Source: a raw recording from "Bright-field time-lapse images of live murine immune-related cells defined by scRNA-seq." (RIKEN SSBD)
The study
The depositors filmed single live mouse cells in bright field, then isolated each with an automated cell picker and assigned its type by single-cell RNA sequencing. One set covers three cell lines (T cell, leukemia, hematopoietic progenitor); the other covers primary blood mononuclear cells (CD4+ T, CD8+ T and B cells).

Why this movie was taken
It is one recording of many in a collection pairing live-cell images with sequencing-defined types, and was not chosen for any event. It shows one primary CD4+ T cell; any other cell in view is of unknown type. No treatment, stimulus or control is recorded; medium, temperature and substrate are unknown. Greyscale transmitted light, 20x objective, one focal plane, no reporter: brightness is optical contrast and depends on focus. 30 frames, 1 min apart, 0 to 29 min. The field is 32 x 32 µm, enlarged 4x from 100 x 100 pixels (0.08 µm per pixel as shown), so fine detail is limited. Contrast is fixed; no frames were dropped or averaged. The crop appears re-centred on the cell (inferred), so travel cannot be read and neighbours or debris may shift.

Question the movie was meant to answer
What do the shape, outline and internal texture of this cell look like over 29 min, and do they change?

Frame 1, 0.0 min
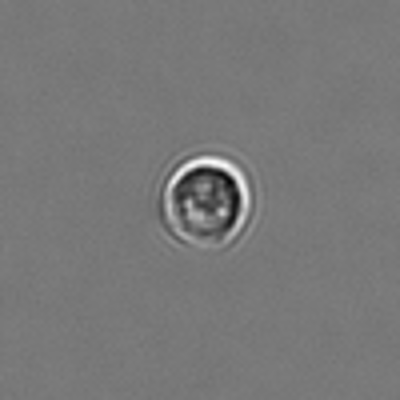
This CD4+ T cell is a mouse blood lymphocyte about 6 to 7 µm across, the size expected of a small resting cell rather than an enlarged, activated blast. In resting T cells generally, a nucleus packed with condensed chromatin fills most of the volume, leaving a thin shell of cytoplasm with a few mitochondria and the centrosome. Beneath the membrane, a cortex of actin and myosin, tied to the membrane by ERM proteins, holds the cell round and supports short microvilli, too fine to resolve here. Chemokine, adhesion or antigen-receptor signals can loosen that cortex locally, so that the cell polarises, with a protrusive front and a trailing uropod. No such stimulus is recorded, so the movie tests how steady the cell's shape and interior are on their own.

At the start the cell is unpolarised: its outline is nearly circular and sharply bounded, with no lamellipodium, uropod or large bleb. The rim is weaker and slightly flattened along one side, which may be a small cortical irregularity or merely tilt or focus. The patchy interior probably reflects chromatin clumps and organelles, though without labels they cannot be told apart. The intact edge and textured interior give no sign of lysis or apoptotic fragmentation.

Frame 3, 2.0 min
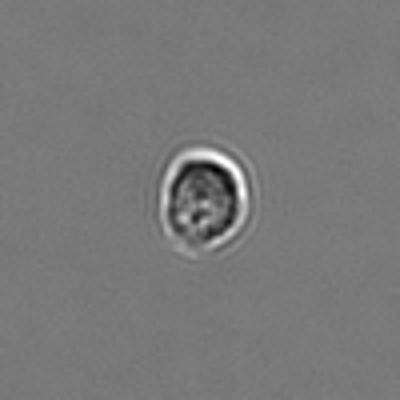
The cell is no longer holding the even, round shape of a resting lymphocyte, and it is on the move: against the faint pattern of the background it travels about 1 µm in the first minute and 2.5 µm in the second. At 1 min one side loses its crisp edge while the opposite side stays smooth and sharply curved. By 2 min the body is egg-shaped, about a fifth longer than wide, with a faint low-contrast bulge at the narrower pole. That pole faces the direction of travel, so the bulge is more likely a thin protrusion where the cortex has loosened than an early uropod, which would trail. Local shifts in actin assembly and myosin tension probably reshape the cell, although a cell that is carried along and rolls could also change its profile.

Coarse granules gather on the weak-edged side in both frames, but this need not mean that cytoplasm and organelles lie there. A round, stationary B cell in the same collection also keeps one weak-edged side and rearranges its texture every minute, so illumination, focus or slow turning could produce both. The outline remains otherwise intact, with no sign of fragmentation.

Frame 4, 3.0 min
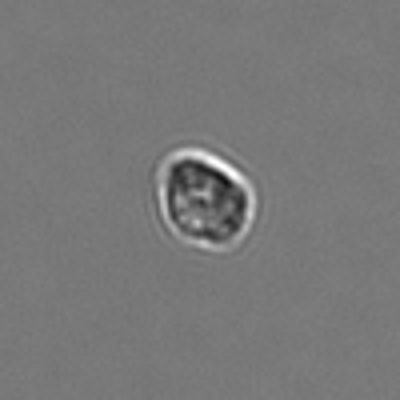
The CD4+ T cell keeps reshaping instead of building on the bulge it had a minute ago, so its cortex appears to be active without a settled front-rear axis. The faint bulge at the narrow pole is gone, and a continuous rim with a shallow dent now closes that end. The opposite flank has straightened between two blunt corners, making the cell broader and angular. Probably the bulge was withdrawn, or filled in as cytoplasm moved, while actomyosin tension rose along the straightened flank. The bulge lay on the leading side and lasted about a minute, which fits a transient protrusion or bleb better than an early uropod, since a uropod trails and in migrating T cells usually persists.

The cell moves about 4 µm during this minute, so losing the bulge did not stop its travel. The coarse texture now spreads across most of the cell; the contents may have shifted, but rolling or a change of focus could also rearrange the pattern. A body that travels this far may well have turned, so part of the change from egg to angular outline could be a new side coming into profile.

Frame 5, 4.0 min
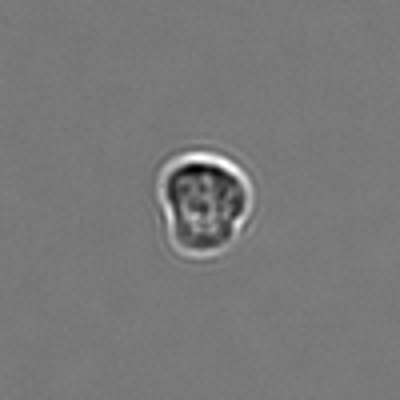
The CD4+ T cell has organised its cortex into two domains, a broad rounded body and a blunt lobe about 2 to 3 µm long, separated by a shallow waist. The lobe occupies the end that was only dented a minute ago, while the straightened flank has rounded out again, so any tension holding it flat was brief. Overall length has hardly changed. The waist therefore owes at least as much to the cell's sides drawing inward as to the lobe pushing out, probably by local actomyosin contraction that squeezes cytoplasm into a more compliant end.

The lobe lies on the leading side of a 7 µm displacement, the fastest minute so far, which makes it a candidate front. One minute of agreement does not establish polarity, and a cell carried passively could present the same view. The lobe's tip is smoother and greyer than the granular body, which suggests mostly cytoplasm, with the nucleus perhaps held behind the waist. Cytokinesis is unlikely, since this small cell shows no preceding mitotic rounding or separation of chromosomes.

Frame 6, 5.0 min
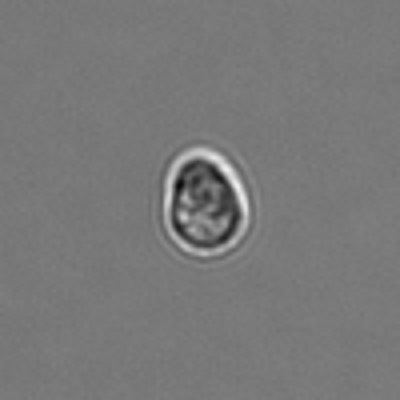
The CD4+ T cell has resolved its waist by filling the lobe: within a minute the lobed end has become the broad end, the former body has narrowed, and the outline is a smooth egg. Length is unchanged while the width has fallen by roughly 7%, so the contents were probably redistributed rather than the lobe withdrawn. Contraction around the old body could have driven cytoplasm, and perhaps the nucleus, through the waist; only a slight flattening of one flank, nearer the narrow end, may remain of it.

Coarse, bright texture now occupies the formerly smooth lobe, as such a transfer would produce, but texture in these cells rearranges within a minute even when the outline stays round, so it adds little support. Migrating lymphocytes are known to pass their contents forward through such constrictions. The broad end does lie toward the leading side of about 3 µm of travel, so it is a candidate front, although rolling during that travel could equally exchange the profiles. The smaller projected area probably means the cell is thicker in depth, since its intact rim gives no sign of material loss.

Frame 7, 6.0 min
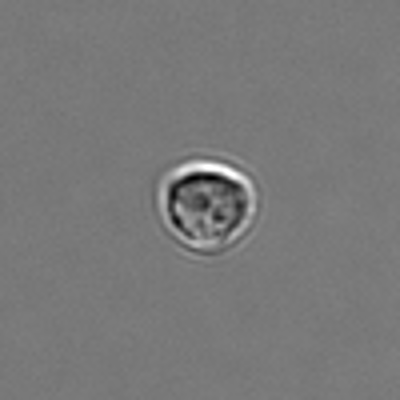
The CD4+ T cell has abandoned its egg shape and become compact. It shortens along its long axis by about a fifth and widens by roughly a tenth, and the narrow end is now a broad, smooth arc. Probably that end was drawn into the body by cortical contraction, or its tension relaxed and the cell recoiled toward round. The narrow end lay on the trailing side of about 3 µm of travel, so this could be rear retraction, but tipping of the long axis toward the viewer could also shorten the cell.

The opposite end has tapered, so breadth was a poor guide to a front at 5 min. Its dark boundary is interrupted, while the arc is strongly defined, recalling the weak-edged and smooth sides seen at 1 min. This may be a locally thinner or looser margin, or merely an edge tilted out of focus. Discrete dark spots inside could be chromocentres, which are prominent in mouse nuclei generally, or organelles. The outer rim remains closed, with no sign of lysis.

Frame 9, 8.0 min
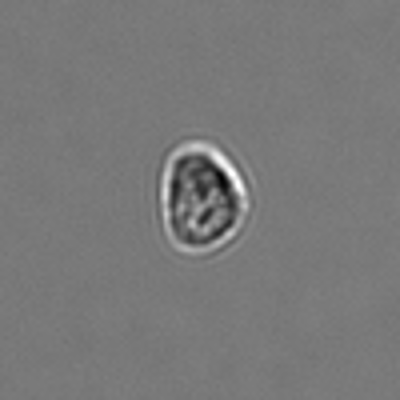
The CD4+ T cell completes its rounding and then breaks symmetry again, so its compact state was a pause between bouts of elongation. At 7 min its outline is nearly a circle about 7 µm across, and it has moved less than 2 µm. By 8 min it has moved almost 5 µm and is roughly a fifth longer but only slightly narrower, with one long flank almost straight and a blunt corner opposite. Such uneven flanks suggest that actomyosin tension varies around the cortex, probably tightening some stretches while the ends yield.

The projected area grows by perhaps 15%, too quickly for growth, so the cell has probably become thinner in depth. An elongated cell standing on end at 7 min and then tipping over as it travels would look much the same, making reorientation a serious alternative.

The margin is dark nearly all round again, so the gap at 6 min was a passing state or focus effect. A short dark rod inside could be a mitochondrion, folded chromatin or a nuclear crease; the rearranged texture does not decide.

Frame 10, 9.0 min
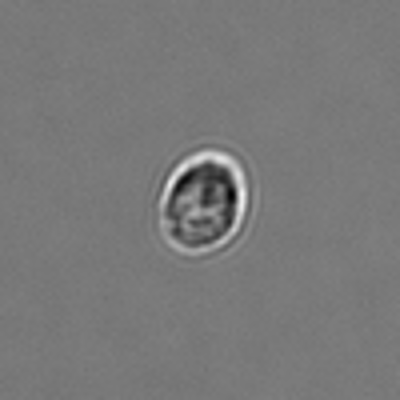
The CD4+ T cell stays elongated but smooths its outline, so this bout of shape change has outlasted the uneven cortical tension that seemed to accompany it at 8 min. The blunt corner is gone, the opposite flank is gently curved, and the cell is a slightly smaller, regular oval. Probably cortical tension evened out and drew the corner in, although a small roll during about 3 µm of travel could also hide it.

The long axis has swung by roughly 25°, and the central dark patch and the rod-like feature below it, if they are the same structures, have turned in the same direction. Some of this change is therefore probably whole-body turning rather than local remodelling. The rod is fainter and has turned further, so it may also have moved or left focus, and it remains unidentified.

One flank near the broader end again has a weak, interrupted margin. The weak stretch has stayed on the same side of the view since the start although the cell's axis has turned, as it also does in a round, stationary B cell of this collection. It is therefore more likely an effect of illumination or focus than a compliant stretch of cortex, and no protrusion emerges there.

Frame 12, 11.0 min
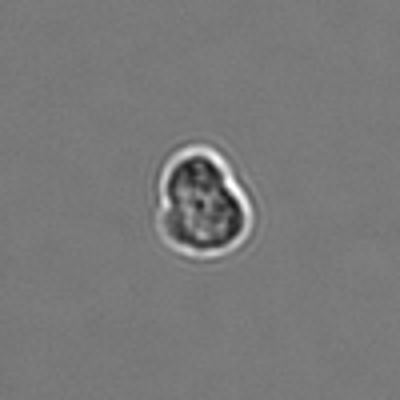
The CD4+ T cell renews its shape change and pinches into two domains again, so the waist at 4 min was not a one-off. At 10 min it becomes a pear, with one end narrowed, one flank straightened and the broad end flattened. By 11 min an indentation on each side, slightly staggered, separates a smaller lobe from a broader body. Probably an uneven belt of actomyosin tightened here, or the cortex on either side yielded. Outline length and width both exceed those at 9 min by nearly a tenth, so the cell has probably also flattened in depth.

The cell moves about 5 µm in the second of these minutes, and this time the smaller lobe trails, unlike the lobe at 4 min. Just past one indentation, a smooth, grey, weakly bounded bulge appears, perhaps a bleb or thin protrusion containing few organelles. It lies on a flank and slightly behind, so it is not an obvious leading edge, and its weak boundary falls where the margin is generally weak in this view. The sloping flank switches sides between 10 and 11 min, so rolling may have brought a different surface into profile. The rod is no longer recognisable, and no stable front is established.

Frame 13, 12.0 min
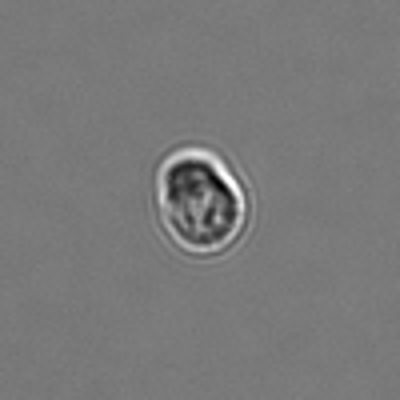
The CD4+ T cell releases its second waist within a minute, again ending as a single compact oval instead of keeping two domains. The smaller lobe has broadened while the former body has narrowed toward its far end, much as after the first waist. Contraction around the body probably pushed contents back into the lobe as the belt relaxed, although rolling could also exchange the profiles. One indentation has flattened into a straight flank, which may still be under tension.

The grey bulge beside the other indentation is gone, leaving a smooth closed margin with a weak stretch near its old site. Such brevity fits a bleb, which in other cells retracts as actin and myosin rebuild beneath the membrane, but the bulge may only have turned out of profile. Overall length and width shrink by roughly 5–10%, so the cell has probably thickened again. The central dark spot gives way to short oblique bars, showing internal rearrangement, reorientation or refocusing; they cannot be matched to the earlier rod.

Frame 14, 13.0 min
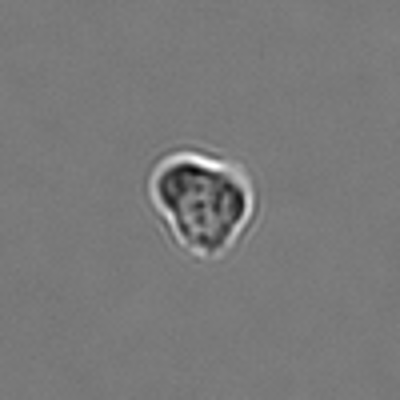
The CD4+ T cell's respite as a compact oval lasts no more than a minute: its cortex now yields at several places at once, giving a rounded triangle with two blunt shoulders and a tapered end. It widens across the shoulders by about 15% while its length changes little, and its projected area grows by about 8%, so its contents have probably both spread sideways and flattened somewhat. The flank that was straight at 12 min has become a shallow dent between the shoulders, supporting the idea that it was under tension. A second flank is slightly concave, so contraction is probably drawing in separate patches rather than tightening a single belt. Rolling could expose these contours, but the smooth oval gave no hint of them.

A faint grey fringe beside the dent may be a thin protrusion or shallow bleb, or a tilted edge. The tapered tip has an interrupted margin and a row of dark spots leading toward it. The shape alone would suggest a broad front and narrow rear, but the cell has moved about 2.6 µm with the taper on its leading side. Shape is therefore a poor guide to polarity here.

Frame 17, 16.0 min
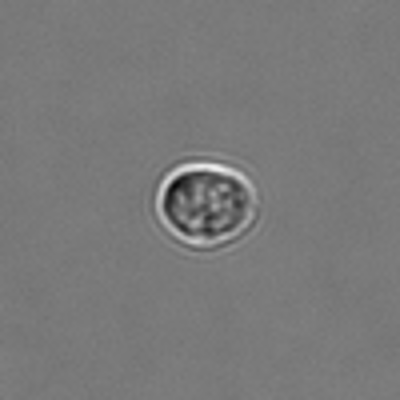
The CD4+ T cell returns to a compact oval, this time over three minutes instead of one, as its separate patches of contraction relax in turn. By 14 min the grey fringe is gone and the shoulders are less pronounced. The tapered end then blunts and by 15 min is largely drawn into the body; it had pointed roughly in the direction of travel, so it was neither a lasting front nor a uropod. The dent between the shoulders persists as a shallow hollow until 15 min and is smoothed out by 16 min. This persistence favours sustained local cortical tension over a chance view of a rolling cell.

The cell moves some 9 µm over these three minutes. Its long axis swings markedly, but the dented flank does not turn steadily with it, so withdrawal of the taper probably accounts for much of the swing. Projected area falls by roughly a tenth, suggesting renewed thickening. The weak margin moves about a quarter of the way round the outline, from the taper to one end of the new oval, so it does not mark one fixed stretch of cortex. The row of dark spots has dispersed or left focus.

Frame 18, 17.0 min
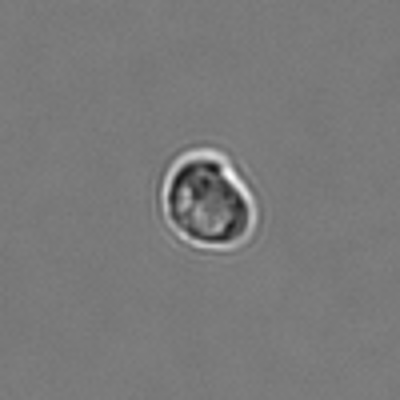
The CD4+ T cell ends its compact phase within a minute by drawing in one flank. The oval becomes a lopsided bean: the flank is nearly straight, with a small, sharp notch where it meets a rounded shoulder, while the opposite side stays convex. Projected area grows by about a tenth, so the cell has probably flattened a little as well as displacing contents. Unlike the two earlier waists, the indentation is one-sided, which suggests a local patch of actomyosin contraction, or a fold beside a swelling shoulder, rather than a belt.

At the other end of this flank, on the leading side of about 4 µm of travel, a smooth grey cap lies outside a dark curved band. This is probably organelle-poor cytoplasm, and the band could be the edge of the nucleus, although no label confirms it. The weak margin seen at 16 min has closed, and the coarse mottling has given way to a smoother centre with dark spots near the shoulder. The long axis has swung too, so rolling probably contributes. One frame does not make the cap a front.

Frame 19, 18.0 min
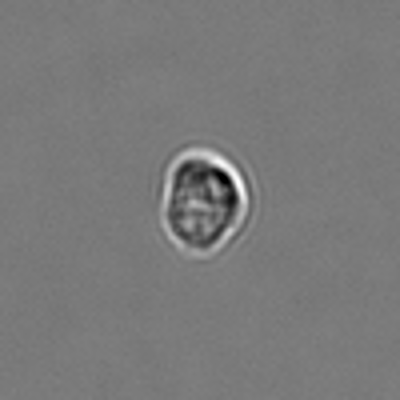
The CD4+ T cell reverses its one-sided indentation within a minute: the notch is gone and the flank that was drawn in now bulges outward, while the opposite, formerly convex side flattens. The paired change suggests that tension eased at the notch as the cortex tightened across from it, pushing cytoplasm, and perhaps the nucleus, back into the relaxed side. Projected area stays about the same, which fits displacement of contents rather than spreading. The notch's short life argues against a stable fold, although rolling could have turned it out of profile.

The far end now tapers to a blunt tip beside another straight flank, another asymmetry that does not yet amount to a uropod. The grey cap and dark band have disappeared and coarse texture with a pale crossbar spans the interior, so my tentative reading of the band as the nuclear edge gains no support. The long axis has swung again, and turning probably contributes to the rearrangement. The closed margin still shows no sign of damage.

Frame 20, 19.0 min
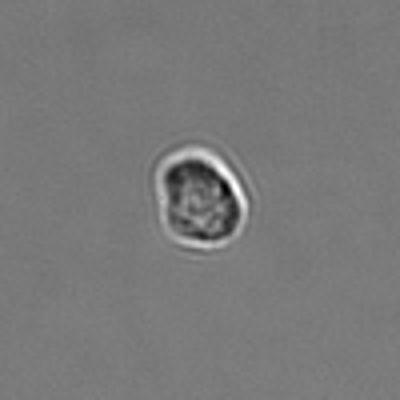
The CD4+ T cell draws its tapered tip back into the body within a minute, so that asymmetry was another transient shape and not a uropod. A broad, gently curved base replaces the tip. Length, width and projected area change by only 2–3%, no more than can be measured, so its contents have probably shifted sideways without flattening.

The flank that flattened at 18 min now sinks into a shallow dent between two rounded shoulders. This progression fits tension continuing to build there, probably from a patch of actomyosin, and resembles the dent that lasted from 13 to 15 min. The opposite flank, which had bulged, is straightening, so the cortex may be tightening on both sides while the corners yield.

The pale crossbar has given way to finer, curled central texture with dark patches around the periphery. This could be the nucleus ringed by organelles, but rolling or refocusing could produce it. The rim remains closed.

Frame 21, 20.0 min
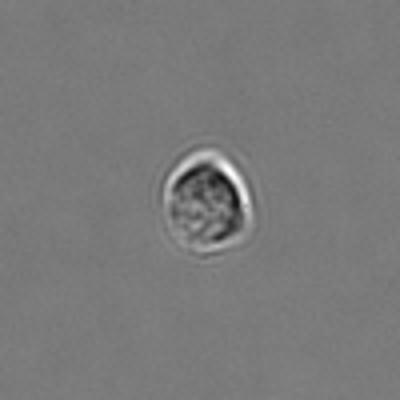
The CD4+ T cell releases the flank dent within a minute, becoming a blunt teardrop. The dented flank now curves outward, while one of its bordering shoulders has flattened into a slope that meets the opposite flank at a blunt peak. Tension has probably eased in the dent and tightened across that shoulder, pushing contents back into the relaxed side. Unlike the dent at 13 to 15 min, this one did not persist, so my comparison of the two was premature. Rolling could also have turned it out of profile.

The cell is about 5% shorter, with its width unchanged and its projected area about 5% smaller, perhaps a modest thickening. Its margin is dark and crisp around the peak but fades beside the other former shoulder, where the cortex may be looser or the edge tilted out of focus; no distinct bleb emerges. Mottling replaces the curled centre and much of its dark surround, so the nucleus-ringed-by-organelles reading gains no support. The peak lies toward the trailing side of about 3 µm of travel, but it is too new to call a uropod.

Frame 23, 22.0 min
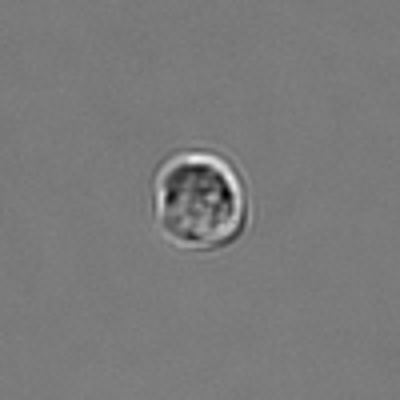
The CD4+ T cell draws its blunt peak back into the body and rounds up over two minutes, so that end was neither a lasting front nor a uropod. By 21 min the peak is a smooth arc, while the side whose margin had faded forms the narrower end, with its boundary now interrupted. Cortical tension probably eased at the peak and the contents shifted away from it. The interrupted boundary lies where the margin is often weak in this view, so tilt or focus explains it at least as well as a compliant cortex, and no bleb emerges there.

By 22 min this margin has closed and the cell is more nearly circular, with one slightly flattened flank, probably as tension evened out around the cortex. It has moved about 7 µm in this minute, nearly three times as far as in the minute before, so this displacement does not depend on an elongated shape. A pale crescent now lies inside the rim on a neighbouring side, perhaps organelle-poor cytoplasm or a tilted edge. Dark patches have moved to the periphery, but rolling could rearrange them. The brief gap was not rupture, since the cell keeps its texture and size.

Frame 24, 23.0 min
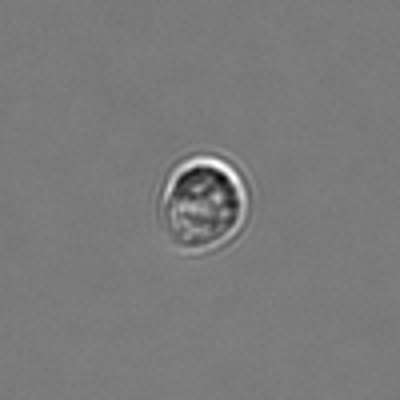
The CD4+ T cell leaves its near-circular state within a minute, becoming a slightly tapered oval, so even cortical tension was again only a pause. It lengthens modestly while its projected area changes little, which suggests that its contents shifted toward one end without much spreading. The flank that held the pale crescent has drawn in to a gentle slope. If the crescent was organelle-poor cytoplasm, contraction there probably displaced it, although turning could also have hidden it.

The rim is now smooth and strongly defined around the broad end, but fades along the flank that was flattened at 22 min and around the adjoining taper. A looser cortex is possible, but the interior also grades from dark beneath the crisp arc to paler, barred texture near the weak margin. That shared gradient makes tilt or a height difference at least as likely. No bleb or uropod emerges, and the cell's retained size and texture argue against rupture.

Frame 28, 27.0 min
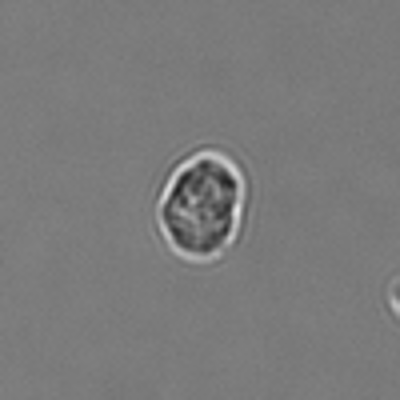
The CD4+ T cell closes the weak margin within a minute, pauses as a smooth oval, then enters another bout of elongation with several flattened stretches of cortex. At 25 min it broadens, and a shallow corner on each side marks off a cap at one end. By 26 min it is longer, with one straight flank, a blunt corner opposite and a faint fringe at the capped end, perhaps a small bleb or thin protrusion. By 27 min most of the fringe is gone, leaving a small break in the rim nearby.

The cell covers about 24 µm in these four minutes, its fastest stretch yet, with 9 µm in the last minute alone. The corner and straight flank swap sides between 26 and 27 min, as tension relaxing on one flank and tightening on the other would produce, although rolling about the long axis during that travel explains it equally well. The cell ends about 10% longer than at 23 min with little change in width, so it has probably flattened or tipped. Its rim contrast is now more even, which favours my earlier tilt or height reading over loosened cortex. Another object at the field edge does not touch it.

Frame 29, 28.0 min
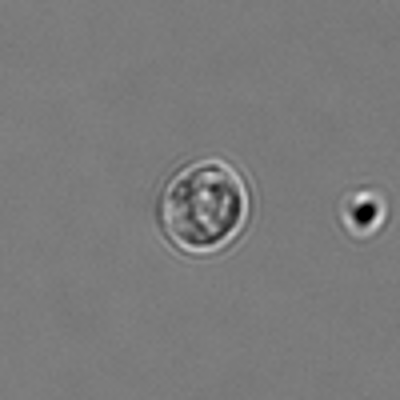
The CD4+ T cell ends its elongation within a minute, shortening by roughly 15% with little change in width to become a nearly round oval. Projected area falls by a similar amount, so the cell has probably thickened as tension evened out around its cortex. The straight flank and blunt corner opposite have both relaxed into curves, leaving only a slight peak at one end. It moves nearly 8 µm while doing so, so rounding does not halt its travel. Tipping of the long axis toward the viewer would also shorten the cell, and remains a serious alternative.

The rim break has closed, so it marked neither rupture nor a lasting protrusion. The boundary is now thinner and the interior more strongly patterned, with pale patches and a dark crescent along one flank. Thickening or a focus shift could produce this, so it need not mean that chromatin or organelles have reorganised. The weaker margin opposite the crescent again suggests tilt. A small dark body nearby, of unknown identity, does not touch the cell, so contact does not explain the rounding.

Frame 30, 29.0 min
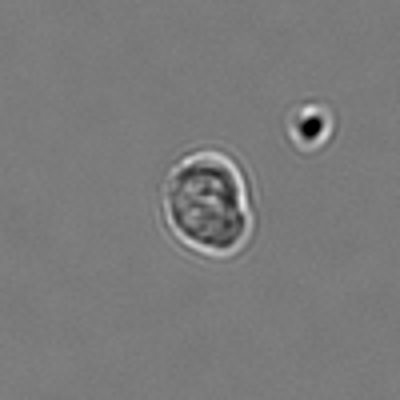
The CD4+ T cell breaks its near-round state within a minute, lengthening by about a tenth with little change in width and drawing in one flank. A small notch there sets off a rounded lobe, while the opposite side stays largely convex. As at 17 min, this suggests a local patch of actomyosin contraction displacing contents toward the ends, although turning could also bring a fold into profile. The larger projected area suggests flattening or tipping.

A smooth grey cap beyond a dark curved band again lies at the end away from the lobe. It trails here but led at 17 min, so if it is organelle-poor cytoplasm beside the nuclear edge, it does not mark a front. The small body has kept its place on the background pattern while the cell moved about 8 µm, with the lobe on its leading side. It is therefore the cell that travels, and the body did not drift to its new position.

Over 29 min the cell repeatedly elongates, pinches and rounds without keeping a recognisable front or uropod or losing integrity, yet it covers about 112 µm along a nearly straight path. Its cortex is probably active without stable polarity. It may be crawling, or it may be carried, since three other T cells in this collection head roughly the same way, one of them still moving after rounding up.

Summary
A small lymphocyte's shape depends on a thin actomyosin cortex around a nucleus that, in resting T cells generally, fills most of the cell. Where the cortex tightens, contents are pushed toward stretches that yield. This CD4+ T cell probably works this way, although no cortical protein is labelled and rolling may contribute.

The cell starts nearly round, becomes egg-shaped by 2 min, and pinches into two domains at 4 and 11 min, each waist opening within a minute as the broad and narrow ends exchange. It is compact at 6–7 min, a rounded triangle at 13 min, and oval again by 16 min. One flank notches at 17 min, another dents at 19 min, and a blunt peak forms at 20 min. The cell rounds by 22 min, elongates by 27 min, becomes a near-round oval at 28 min and notches again at 29 min. Measured against the background pattern, it meanwhile travels about 112 µm along a nearly straight path, at 1 to 9 µm/min. No recognisable uropod persists, and the intact margin and retained texture give no sign of lysis, division or apoptotic fragmentation.

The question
The movie answers partly. Shape and outline clearly change: the cell is nearly circular at 0 and 7 min and close to it at 22 min, waisted at 4 and 11 min, triangular at 13 min, teardrop-shaped at 20 min and notched at 29 min. Its length ranges from about 6.8 to 8.5 µm, while its width stays near 6 to 7 µm. A B cell from the same plate, by contrast, stays close to circular and keeps a nearly constant area. The margin stays largely continuous. Its weak stretches mostly fall on one side of the view, as they also do in that stationary B cell, so tilt, focus or illumination probably explains most of them.

Internal texture also varies, from discrete dark spots (6, 13 min) to mottling (20 min) and curved bands (29 min). The B cell's texture changes just as completely from minute to minute while it stays round, so these patterns cannot be read as reorganisation linked to shape. The cause of the reshaping, the identity of the internal structures and the cause of the travel remain unresolved.

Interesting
1. Cortical indentations recur at different sites without stable polarity, and most last about a minute, though one dent lasts from 13 to 15 min. They could be exploratory contractions or faltering migration. I am confident of the shape changes, less so of contraction, because a lumpy cell that rolls as it travels would also show changing profiles. Imaging labelled actin and myosin in three dimensions, with and without a ROCK or myosin inhibitor, would test this.

2. Ends exchange after the waists at 4 and 11 min, and a grey cap beyond a dark band appears at 17 and 29 min. The nucleus may be moving through constrictions, with the band marking its edge. Confidence is low, since rolling could mimic both, and the cap leads the travel at 17 min but trails at 29 min; a live DNA stain with a membrane dye and z-stacks would decide.

3. The cell travels steadily although it has no lasting front. Between 28 and 29 min a small body stays fixed on the background while the cell moves 8 µm, so the travel is real relative to its surroundings. Such speeds are plausible for T cells, which average more than 10 µm/min in lymph nodes (PMC4865483), and lymphocytes can even swim by self-driven shape change toward an attractant (PMC9614430). Against self-propulsion, speed shows no clear relation to elongation, and three other T cells in the collection, on two plates, head roughly the same way, one of them still moving after rounding up; drift or flow could do this. Yet two B cells stay put under the same measurement. Inert beads in the medium and an inhibitor of actin or myosin would separate crawling from carriage.

